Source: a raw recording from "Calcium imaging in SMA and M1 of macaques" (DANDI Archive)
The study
The authors expressed the calcium indicator GCaMP6f with AAVs, preferentially in projection neurons, in deep layers of the supplementary motor area (SMA) or primary motor cortex of rhesus macaques. They imaged through an implanted gradient-index lens with a head-mounted one-photon miniscope, at rest or during arm reaching.

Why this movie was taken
It is one of many recordings collected to compare neuronal activity between rest and reaching, and to examine synchrony and sequences. Here monkey Q (female, 5 years) is awake at rest, with no task or stimulus; the region is SMA. Left: raw fluorescence, mostly out-of-focus glow. Right: the same field as dF/F with diffuse background removed, above each pixel's 25th percentile, black 0 to white +1.9%; active neurons appear as bright spots, fine speckle is noise, and tissue movement can outline vessels or steady spots. The clip runs 0 to 59.7 s in 200 frames, about 0.3 s apart, each averaging 3 raw frames (10 Hz). It was placed around one randomly chosen event from the authors' event table and may be uneventful. Motion and bleaching are uncorrected; the scale is not recorded.

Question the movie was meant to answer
Which SMA neurons, if any, show calcium transients at rest, when, and do any coincide?

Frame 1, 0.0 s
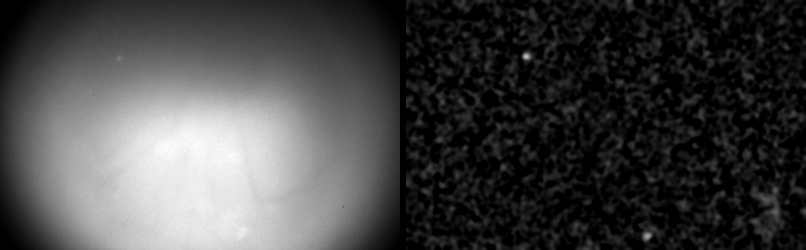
Deep-layer projection neurons of the supplementary motor area are being watched in an awake, resting monkey. These pyramidal-type cells send output toward motor cortex, striatum, brainstem and spinal cord, and from other work SMA is tied to preparing and sequencing movement. When such a neuron fires, voltage-gated channels admit calcium, GCaMP6f binds it and brightens within tens to hundreds of milliseconds, then fades over roughly a second as calcium is cleared; bursts last longer, and isolated spikes may go unseen. The raw glow pools fluorescence from out-of-focus somata and neuropil, crossed by thin, dark branching lines where blood vessels probably absorb light. With no task or cue, the recording asks which cells fire spontaneously, and whether any do so together.

At the start, most of the population is quiet at this sensitivity: the close-up holds only noise-level speckle. Two compact, soma-like spots stand above their own baselines, one in the dim tissue and one at the edge of the bright tissue, and both match spots in the raw image. They may be two neurons already in a transient, but one frame shows neither onset nor decay, and slight tissue movement of steadily bright cells could look similar. The faint, irregular patch near the lens margin looks more like movement or neuropil than a single soma.

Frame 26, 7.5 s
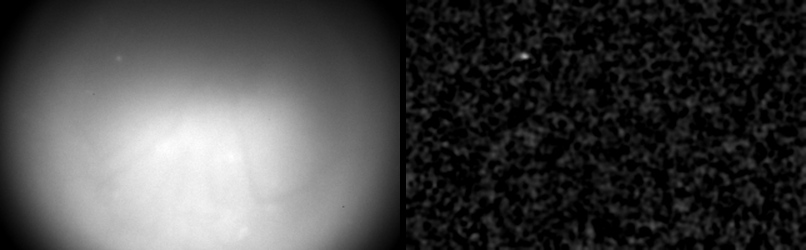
The neuron at the lower edge of the bright tissue most likely fired a spontaneous burst. Already raised at the start, its GCaMP6f signal steps up at 0.9 s, peaks near 2.4 s, is falling by 3.3 s, weak by 5.1 s and back in the noise by 6.3 s, and its soma brightens and dims in the raw image too. The abrupt step followed by a further climb suggests repeated spikes adding calcium faster than pumps and exchangers remove it, with clearance winning once firing slows.

The cell in the dim tissue behaves differently: it stays visible throughout, mainly flattening in outline, so a steadily bright cell shifting slightly with the tissue fits better than a transient.

The diffuse patch near the lens margin does not simply follow the burst. It is still strong at 4.2 to 4.5 s, when the neuron has lost well over half of its raw-image rise, and fades only after 5.1 s. Its persistence weakens the earlier preference for a brief movement: out-of-focus somata or neuropil may have been active, though a focus shift remains possible. No other soma clearly joins in.

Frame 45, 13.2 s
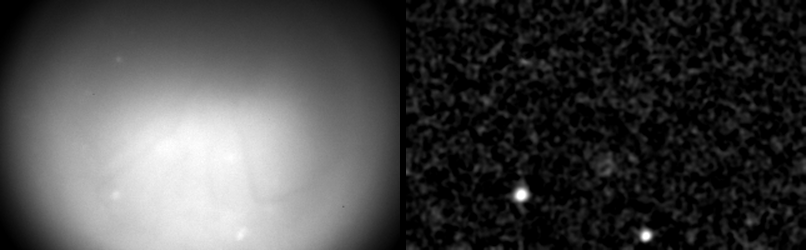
SMA's resting activity now comes in two brief pairings rather than single-cell firing. At 9.6 s two neurons brighten within the same 0.3 s frame, one at the border of dim and bright tissue and one deeper in the bright tissue; both sites were in the noise at 9.3 s. The border neuron is strongest at once and already falling by 10.2 s, while its partner begins as a broad glow and tightens to a compact soma that peaks at 10.2 s. By 11.4 s only a faint trace of the border neuron remains, so each probably fired a short burst. The partner's diffuse start may be proximal dendrite, neuropil or a blurred neighbour.

A different pair follows. The lower-edge neuron, the cell that burst at the start, jumps from the noise to an intense signal at 11.7 s. Another soma, only flickering faintly before, fires abruptly at 12.9 s and is intense and newly distinct in the raw image by 13.2 s, when the lower-edge cell also climbs again. Their onsets are about 1.2 s apart, so the overlap owes much to slow calcium clearance, although the lower-edge cell's second rise could reflect shared input or chance.

The steady cell in the dim tissue weakens after 9.6 s while staying visible in the raw image, still favouring slow drift over firing.

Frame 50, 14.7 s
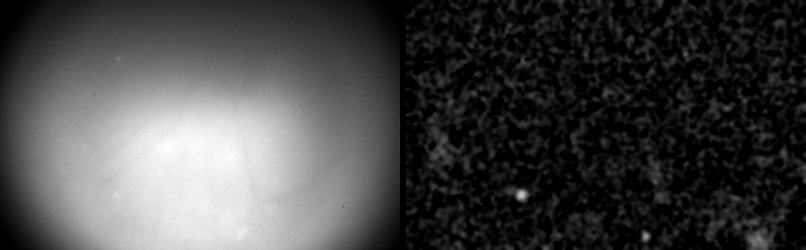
Both neurons of the second pairing are now in their clearance phase. The lower-edge cell falls steadily from 13.2 s to a faint spot by 14.7 s. The other soma dims over the same period but remains clearly raised, and its raw-image spot fades too. Firing has probably slowed or stopped in both, letting pumps and exchangers remove calcium and GCaMP6f release it. The lingering signal could reflect a larger calcium load or a few late spikes; clipping at the display maximum hides the true peaks. Their shared decline adds little evidence for common drive, since clearance alone would produce it.

No new soma clearly fires. A diffuse glow in the bright tissue, present at 13.2 to 13.5 s, disperses by 14.1 s, then broad patches emerge near opposite sides of the field from 14.4 s. Out-of-focus cells or neuropil may be active, but the vessels look less sharp at 14.7 s, so a small movement or focus shift is at least as likely.

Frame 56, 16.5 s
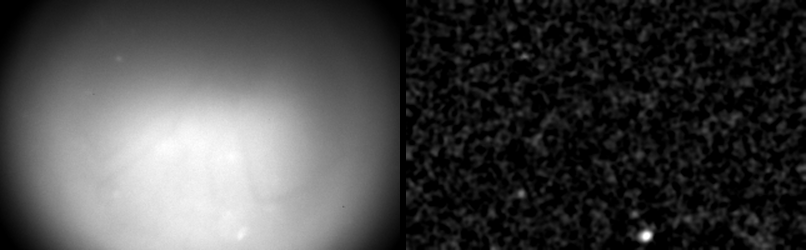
The lower-edge neuron fires again, this time without its earlier partner. Its GCaMP6f signal falls close to the noise by 15.6 s and stays low at 15.9 s. It then jumps at 16.2 s and is intense by 16.5 s, with its soma brightening in the raw image too. Because calcium had come down near baseline first, this is probably a fresh burst, the third separate transient of this cell in the clip, and its rise over about 0.6 s suggests more than one spike. The other soma only keeps fading to a faint trace, over three seconds after its intense phase, which fits a large calcium load or some late spikes. Its failure to join weakens the idea that a fixed shared input drives this pair, though one mismatch cannot exclude it.

The patches at opposite margins part ways: one is gone by 15.6 s, while the other is strongest around 15.0 to 15.3 s and fades slowly. Separate out-of-focus cells or neuropil now look somewhat more likely than one shared movement. A faint soma-sized glow at 15.3 s is too weak to call a transient.

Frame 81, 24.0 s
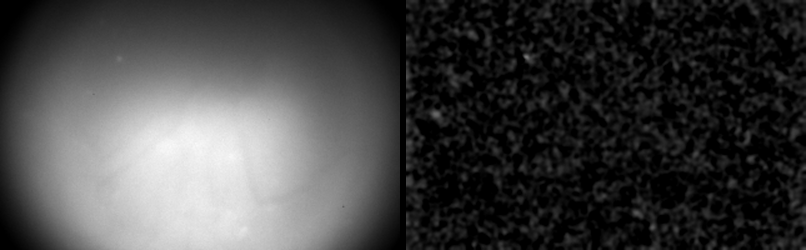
SMA's resting output falls quiet again as the lower-edge neuron's third burst is cleared. Its GCaMP6f signal is still strong but dimmer at 17.7 s and nearly in the noise by 18.9 s, with its raw-image soma fading too. Firing probably stopped soon after the peak, letting pumps and exchangers catch up. Its earlier partner, already a faint trace, also loses its last glow by 18.9 s, and neither clearly fires again by 24.0 s.

A weak curved streak at 18.9 s lies along the bend of a dark vessel and is gone by 20.4 s. Slight tissue movement or a change in vessel diameter explains it better than a neuron firing.

The cell in the dim tissue is not simply fading, as noted before: it strengthens by 18.9 s, dips at 20.4 s, returns, then weakens again. Jitter of a steadily bright cell still fits, though sparse firing is possible.

At 24.0 s a faint soma-sized glow appears near the lens margin, perhaps a transient's onset, but too weak to call.

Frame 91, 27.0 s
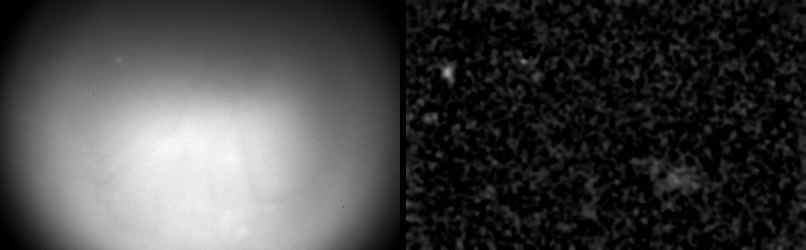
A neuron in the dim tissue near the lens margin fires, most likely a brief, strong burst. Its soma is in the noise at 24.0 s and intense by 24.6 s, then dims through 25.5 s to a weak but distinct spot at 27.0 s. The fast rise and slower fall fit rapid calcium entry followed by clearance, and a signal lasting over two seconds suggests several spikes. A curved extension from the soma is clear at 24.6 s but nearly gone by 24.9 s. It may be a proximal dendrite, where a high surface-to-volume ratio clears calcium faster, or a blurred neighbour.

No other soma clearly joins in, and the lower-edge neuron and its former partner stay quiet. The faint glow noted at 24.0 s belongs to a different spot; it only flickers weakly, so it was not a transient's onset.

At 27.0 s a broad patch appears beside the bent vessel, whose edge looks blurrier, so a focus shift or movement is as likely as out-of-focus activity.

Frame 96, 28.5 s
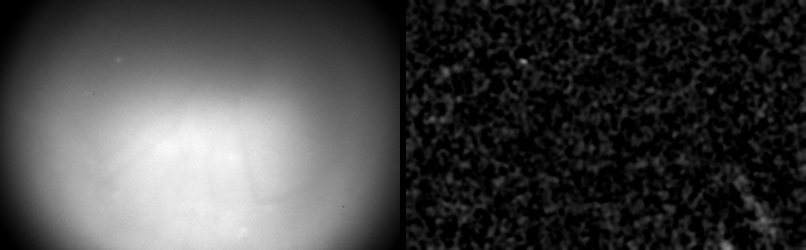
The neuron near the lens margin finishes clearing its calcium, and SMA output falls quiet again at this sensitivity. Its GCaMP6f signal weakens steadily from 27.0 s, is faint by 28.2 s and close to the noise by 28.5 s. The transient lasted nearly four seconds from its rise. That favours a burst with a large calcium load, or a few late spikes, over one isolated spike.

The patch beside the bent vessel probably is not a single firing neuron. It tightens at 27.3 s, but at 27.6 s only a smaller glow remains, farther along near the vessel's bend, and this fades by 28.2 s. A soma would brighten and decay in place. The tissue hardly shifts over this time and the vessel does not sharpen as the patch goes, so a passing movement gains no support; several out-of-focus cells or neuropil are at least as likely.

By 28.5 s an oblique streak appears toward the opposite lens margin. Its length suggests movement or a blurred process more than a soma, and its time course is not yet known.

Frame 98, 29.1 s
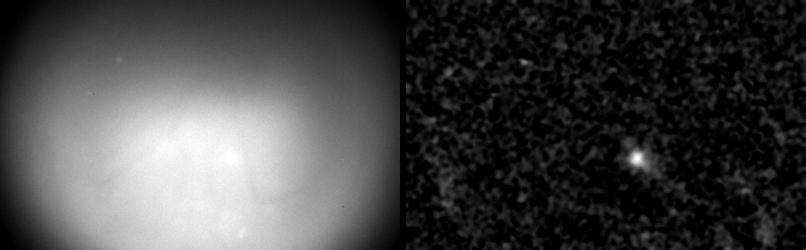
A neuron in the bright tissue, beside the straight limb of the bent vessel, begins a strong spontaneous transient. Its soma is in the noise at 28.5 s, clearly raised at 28.8 s and intense by 29.1 s. Its faint resting spot in the raw image swells and brightens too, while the steady cell in the dim tissue does not change to match, so calcium entry explains this far better than movement. A signal still growing across two frames suggests several spikes, with calcium arriving faster than it is cleared. The halo and faint one-sided extension may be scattered light, proximal dendrite or a blurred neighbour.

No other soma clearly joins in, and the lower-edge neuron stays quiet apart from a faint trace.

The oblique streak changes shape by 28.8 s and largely disperses by 29.1 s. A streak this long and brief is unlikely to be a firing soma. The vessel looks equally sharp throughout, so a focus shift is not supported; a slight sideways drift or out-of-focus processes could produce it.

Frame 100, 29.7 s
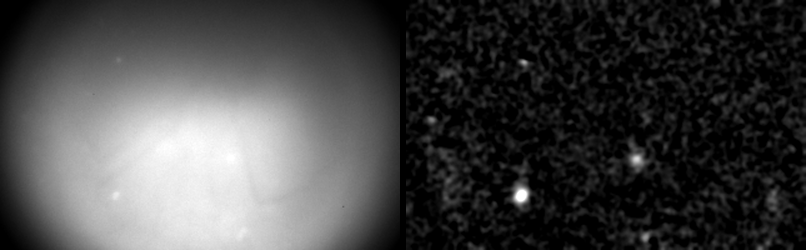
A second SMA neuron starts firing as the one beside the bent vessel begins clearing its calcium. It lies in the bright tissue on the far side from the vessel, at the same place as the soma that overlapped the lower-edge cell at 13.2 s, so this is that neuron's second burst. Its GCaMP6f signal is near the noise at 29.1 s, strong by 29.4 s and close to the display maximum by 29.7 s, while its soma becomes distinct in the raw image. The continued climb suggests a burst of spikes. The vessel-side neuron dims steadily over the same frames, so its firing has probably slowed or stopped.

Their transients overlap, but the clear onsets are roughly 0.6 s apart, so this looks more like a short succession than synchrony. Slow calcium decay makes the overlap outlast any shared firing. A direct connection or common input is possible, but one such pairing could be chance. Its former overlap partner, the lower-edge neuron, does not burst this time.

That lower-edge soma only brightens weakly and gradually through 29.4 and 29.7 s. The tissue is drifting over the same period, so slight movement is likely, with weak activity still possible.

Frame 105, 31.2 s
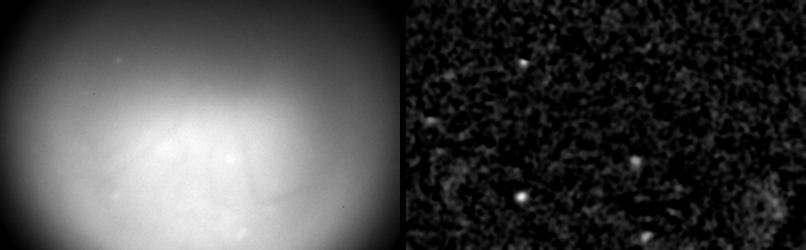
Both neurons of the recent succession are now clearing calcium, so their firing has probably slowed or stopped. The later cell, on the far side from the vessel, dims and shrinks steadily from 29.7 s but is still strong at 31.2 s, while its raw-image soma fades clearly. The vessel-side neuron falls early, then declines only slowly, leaving a weak but distinct spot more than two seconds after its peak. This tail could reflect a large calcium load, a few late spikes or slight movement of its visible resting soma. The overlap continues only because clearance is slow, so it adds no evidence for synchrony.

The lower-edge spot persists and is somewhat stronger from 30.3 s, without a clear rise and decay. Weak firing is possible, but the steady cell in the dim tissue also strengthens slightly, so a small shift could explain both. An elongated patch beside the vessel-side neuron at 30.3 s soon disperses, while another spreads near the lens margin by 31.2 s; neither resembles a single firing soma.

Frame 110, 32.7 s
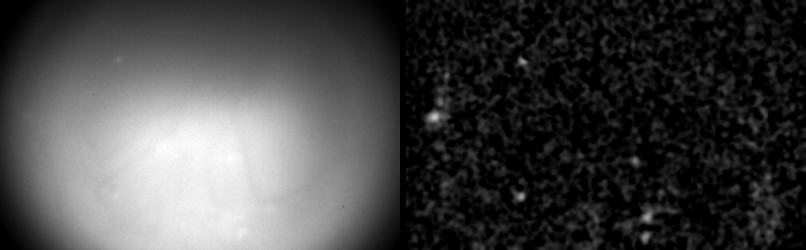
Two somata in SMA appear to start firing together as the earlier succession finishes clearing. One lies in the dim tissue near the lens margin, the other in the bright tissue just inside the lower-edge neuron. Both are near the noise at 32.4 s and clearly raised at 32.7 s, so their onsets agree to within about 0.3 s. Shared input is possible, but so is chance, and one frame shows neither peak nor decay. The marginal cell is not the neuron that burst at 24.6 s: it sits about three soma-widths away, where only a weak glow appeared at 24.0 to 26.1 s. Its thin one-sided extension may be a process or a blurred neighbour. A similar faint glow close to its site from 29.7 to 31.8 s, lost by 32.4 s, may have been weaker activity.

The neuron on the far side from the vessel declines gradually to a weak spot about three seconds after its peak, and the vessel-side neuron dims further, consistent with continued calcium clearance. The steady cell does not brighten, arguing against a shared shift. The broad patch at the opposite margin lingers weakly, more like out-of-focus signal than one soma.

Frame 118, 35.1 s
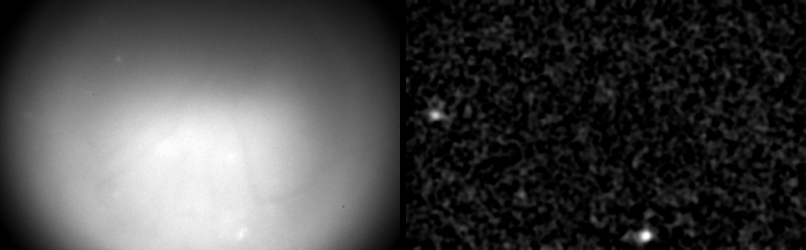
The two SMA neurons that rose together at 32.7 s now part ways, so any shared input probably governed only their start. The cell just inside the lower-edge neuron peaks at 33.0 s, has dimmed by 33.3 s and is near the noise by 34.2 s, which fits a short burst followed by clearance. The marginal neuron becomes intense at 33.0 s and holds that level to about 34.2 s, then declines, losing roughly a third of its raw-image rise by 35.1 s. A plateau of over a second probably needs continued spiking to offset calcium removal.

The lower-edge neuron then fires its fourth separate burst. Its weak signal sinks almost into the noise by 34.2 s, is faint at 34.8 s and intense by 35.1 s. The steady cell in the dim tissue fades over this period and does not recover with it, making calcium entry more likely than a shared shift. It starts over two seconds after the pair, so its overlap with the marginal cell is not synchrony.

Both neurons of the earlier succession fade close to the noise.

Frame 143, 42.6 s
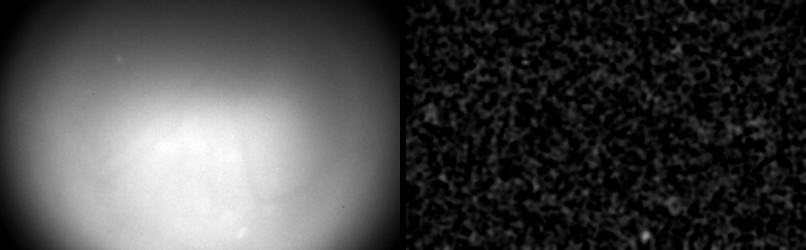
SMA output winds down as two overlapping bursts are cleared, with one brief transient between them. The lower-edge neuron stays intense from 35.4 s past 37.2 s, its largest and longest burst so far, then falls to a weak spot by 39.0 s. It rises again briefly to 39.6 s before fading, probably a few further spikes. The marginal neuron, already past its plateau, dims through 36.3 s to a weak spot at 37.5 s and is lost by 39.0 s, so the continued firing that probably sustained it has slowed or stopped.

Meanwhile the neuron at the border of dim and bright tissue, which fired as one of the pair at 9.6 s, fires again. It was in the noise at 38.1 s, rises at 38.4 s, peaks at 38.7 s and is nearly back by 39.9 s. A few spikes would suffice. Its earlier partner stays silent and both other cells are decaying, so this event gives no sign of synchrony.

The lower-edge signal then persists weakly and unevenly to 42.6 s over its visible resting soma; sparse spikes or slight movement could explain this. Diffuse patches near the vessel bend at 41.4 s largely fade by 42.6 s and do not resemble single-cell transients.

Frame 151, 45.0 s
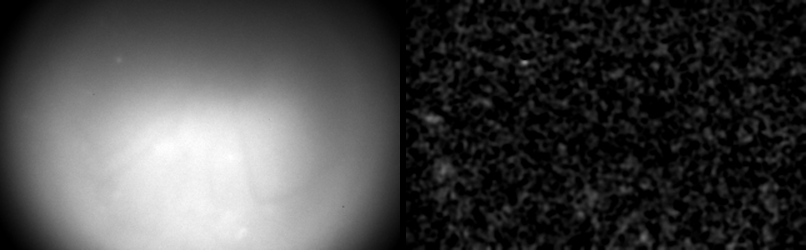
SMA output at the level of single cells stays quiet: no soma completes a convincing rise and decay. The soma at the lower-edge spot loses most of its weak GCaMP6f signal after 42.6 s and is hard to separate from the noise by 44.1 s, leaving only a faint trace at 44.7 and 45.0 s. Its resting soma stays visible in the raw image, so either sparse spiking has waned or a small shift has ended.

At 44.1 s a broad glow with a brighter core appears beside that spot, but it is gone by 44.7 s. Something this diffuse and brief fits passing movement or out-of-focus activity better than a burst, which in this clip usually takes over a second to clear.

The steady cell in the dim tissue, near the noise from 42.9 s, reappears at 44.7 s and persists at 45.0 s, as faint patches strengthen along the nearer lens margin. Their joint return favours a slight shared shift over coincident firing, though weak out-of-focus activity remains possible.

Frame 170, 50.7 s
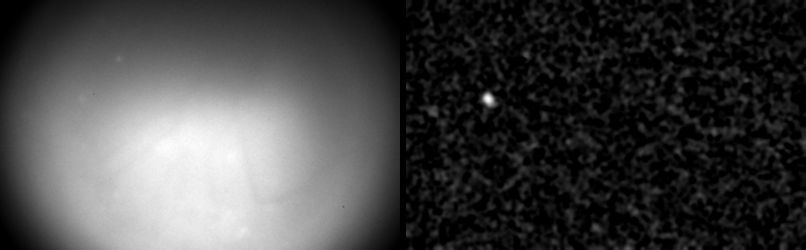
Three SMA neurons fire one after another, without a shared onset. The marginal neuron that burst at 32.7 s goes first: its GCaMP6f signal rises at 45.3 s, stays high to about 46.5 s and decays by 48.6 s, and its soma brightens in the raw image to most of its earlier peak. The vessel-side neuron follows, rising at 46.8 s, peaking at 47.1 s and fading over about 1.5 s. Each has a fast rise and slower decay that a small, slow tissue shift would not give, so calcium entry is the better reading.

The neuron at the border of dim and bright tissue then fires its third and longest burst. It is near the noise at 49.2 s, intense by 49.8 s, dips at 50.1 s and climbs again by 50.4 s, remaining strong at 50.7 s. The second climb points to renewed spiking after partial clearance, rather than one prolonged decay.

The lower-edge soma and the steady cell in the dim tissue also strengthen, but slowly and weakly, peaking around 46 to 47 s and fading together. That shared, gradual course follows a slight sideways drift of the tissue, so movement remains likelier than firing for those two. A diffuse patch at the margin from about 47 s may be out-of-focus activity.

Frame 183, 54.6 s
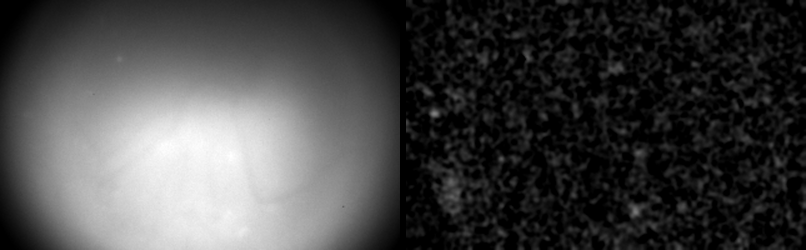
The vessel-side neuron fires again as the border neuron's burst is cleared. Near the noise at 51.0 s, its GCaMP6f signal is strong at 51.3 s, peaks at 51.6 s and then falls gradually to a faint trace by 54.0 to 54.6 s. The border neuron dims steadily, is weak by 51.9 s and close to baseline by 52.8 s, so its firing has probably stopped. It was intense well before the vessel-side cell rose, so their overlap reflects slow calcium clearance more than synchrony.

The marginal neuron also rises at 51.3 s, from the noise at 51.0 s, in the same frame as the vessel-side cell. The rise is weaker than its earlier bursts and uneven afterwards: it dips by 52.2 s, returns at 52.8 s and lingers. A few repeated spikes fit, making this a possible coincident start, but a weak one.

Two faint spots just inside the lower edge sharpen around 52.8 s, as does the steady cell in the dim tissue. Neither spot lies on the lower-edge neuron or on the inner cell that burst at 33.0 s. Their slow rise follows a small drift of the tissue, so movement of steady structure is likelier than firing, although the longer-lasting one could include some spikes.

The diffuse patch near the margin at 54.0 to 54.6 s is too broad for one soma; it may be out-of-focus activity or a focus change.

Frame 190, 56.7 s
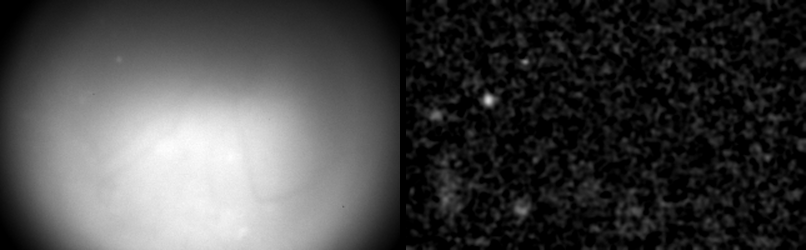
Two SMA neurons appear to start firing together after about two seconds without a clear single-cell transient. One is the border neuron, firing for the fourth time in the clip; the other is a soma deeper in the bright tissue on the same side, about one soma-width from the neuron that burst at 12.9 and 29.4 s, which itself stays dark. Both are in the noise at 56.4 s and raised at 56.7 s, the border neuron much more strongly, so their onsets agree to within about 0.3 s. Rapid calcium entry from a few spikes fits; the steady cell strengthens only slightly, so a shared shift explains this poorly. The border neuron's partner at 9.6 s does not join, so this is a new pairing. Common input or chance could produce it.

The marginal neuron's weak signal and the longer-lasting spot just inside the lower edge both weaken after 54.6 s and return faintly at 56.1 s, favouring slight movement, though sparse spikes are possible.

The diffuse marginal patch stays in place for about two seconds, then weakens at 56.4 s without the steady cell following. Out-of-focus somata or neuropil now look somewhat likelier than a focus change.

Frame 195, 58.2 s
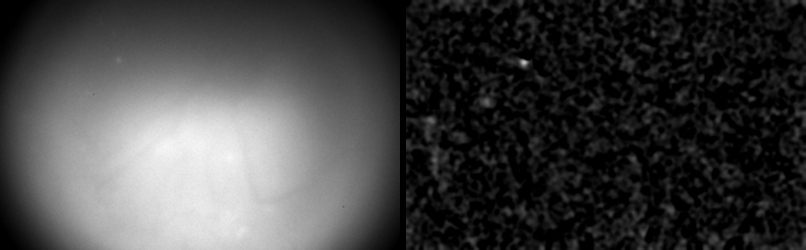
Both neurons of the latest pair complete short transients and clear their calcium, so their near-simultaneous start looks like two brief bursts rather than sustained shared firing. The border neuron is already past its peak by 57.0 s and drops to a weak spot by 57.6 s, where a faint tail lingers to 58.2 s. The deeper cell strengthens until 57.0 s, dims from 57.3 s and is close to the noise by 58.2 s. A peak about 0.3 s later fits a slightly later or longer run of spikes. Common input at onset remains possible, but one pairing cannot separate it from chance.

The steady cell in the dim tissue strengthens and stretches sideways from 57.3 s as the pair fades, while the whole tissue drifts sideways; a small shift still explains this best. A weak spot nearer the margin creeps outward instead of decaying in place, and the diffuse marginal patch thins into a streak. Both suggest movement, weakening the previous preference for out-of-focus activity.

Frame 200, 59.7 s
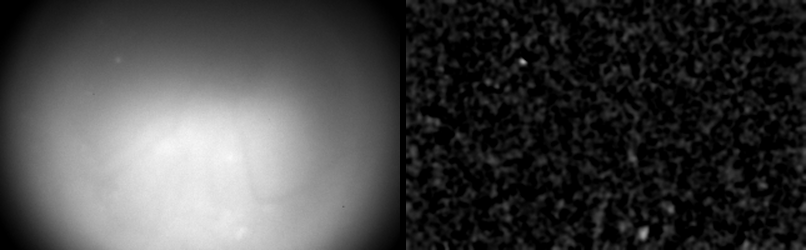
SMA single-cell output ends the clip low, with only the lower-edge neuron climbing and not yet clearly firing. Its GCaMP6f signal is barely more than a streak at 58.5 s, becomes soma-like by 59.1 s and stays raised to 59.7 s. The gradual build could mean a few spikes adding calcium. However, the signal is centred slightly off the place of its bursts, faint glows appear near the vessel-side neuron's resting soma, and the tissue is at its largest sideways displacement of the clip, so a small shift is at least as likely. The steady cell in the dim tissue narrows to a compact spot without brightening to match, leaving both open. No decay is recorded.

The faint tail of the border neuron's transient is nearly lost by 59.1 s, completing clearance, and the weak spot nearer the margin fades too.

Over the minute, neurons fired sparse bursts, and a few did so repeatedly: the lower-edge and border neurons four times each, the vessel-side neuron three times. Three pairs started within about 0.3 s and a weaker fourth is possible. The border neuron took part in two, each time with a different partner, and no pair recurred. If each cell's times were shifted independently, about 0.8 same-frame starts would be expected, and the excess vanishes with a slightly looser criterion, so chance remains a fair explanation.

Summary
Deep-layer SMA projection neurons report firing through GCaMP6f: spikes admit calcium faster than cells remove it, and fluorescence decays as clearance catches up. At rest, most visible neurons stayed near baseline, and a few fired sparse bursts lasting about one to five seconds, several of them repeatedly. The lower-edge neuron burst at the start (peak 2.4 s) and again from 11.7, 16.2 and 35.1 s. The border neuron fired at 9.6, 38.4, 49.8 and 56.7 s. The vessel-side neuron fired at 28.8, 46.8 and 51.3 s, and the neuron across the bright tissue at 12.9 and 29.4 s. One neuron near the lens margin fired once, at 24.3 s; a second marginal neuron fired at 32.7 and 45.3 s, with a weaker rise at 51.3 s. Three others fired once each, as partners at 9.6, 32.7 and 56.7 s.

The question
The movie answers the question well for when single cells fired and only weakly for coincidence. About nine somata show convincing transients at rest. Three pairs start within the same 0.3 s frame, at 9.6, 32.7 and 56.7 s, with a weaker possible one at 51.3 s. Most other overlaps, such as 13.2 and 29.7 s, reflect staggered onsets and slow calcium decay. Shifting each cell's event times independently gives about 0.8 same-frame starts by chance, against three seen (roughly a 4% likelihood), but allowing one more frame of difference removes the excess. No pair recurred, so the evidence for shared drive is slight. Out-of-focus glow and display clipping limit the count. Sub-pixel tissue drift explains part of the weak, slow signal at the steady dim-tissue cell, the lower-edge soma and spots near it, but not the bursts.

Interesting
1. A few cells account for most events: the lower-edge and border neurons fired four times each and the vessel-side neuron three times. They could be more excitable, or better focused with more indicator. Confidence is high for repetition, low for the cause. Motion-corrected traces over longer recordings and targeted electrophysiology would test this.

2. Burst length varies within a cell and between cells starting together. The border neuron fired briefly at 9.6, 38.7 and 56.7 s but for over a second from 49.8 s, with a dip and second rise; the marginal neuron held a plateau after 32.7 s while its partner decayed at once. The border neuron also started with two different partners and twice without one. Confidence is fairly high for the difference, low for shared input. Unclipped traces, spike inference and time-shuffled comparisons over longer recordings would test both.

3. The dim-tissue cell stays visible in the raw image, while its dF/F signal lies on one edge of the soma at 0.0 s and on the opposite edge around 31 s. That edge switching is what slight displacement of a steadily bright cell produces. Confidence is fairly high that movement contributes, low for firing. Registration, a calcium-independent fluorophore and head-motion or pulse recordings would separate them.

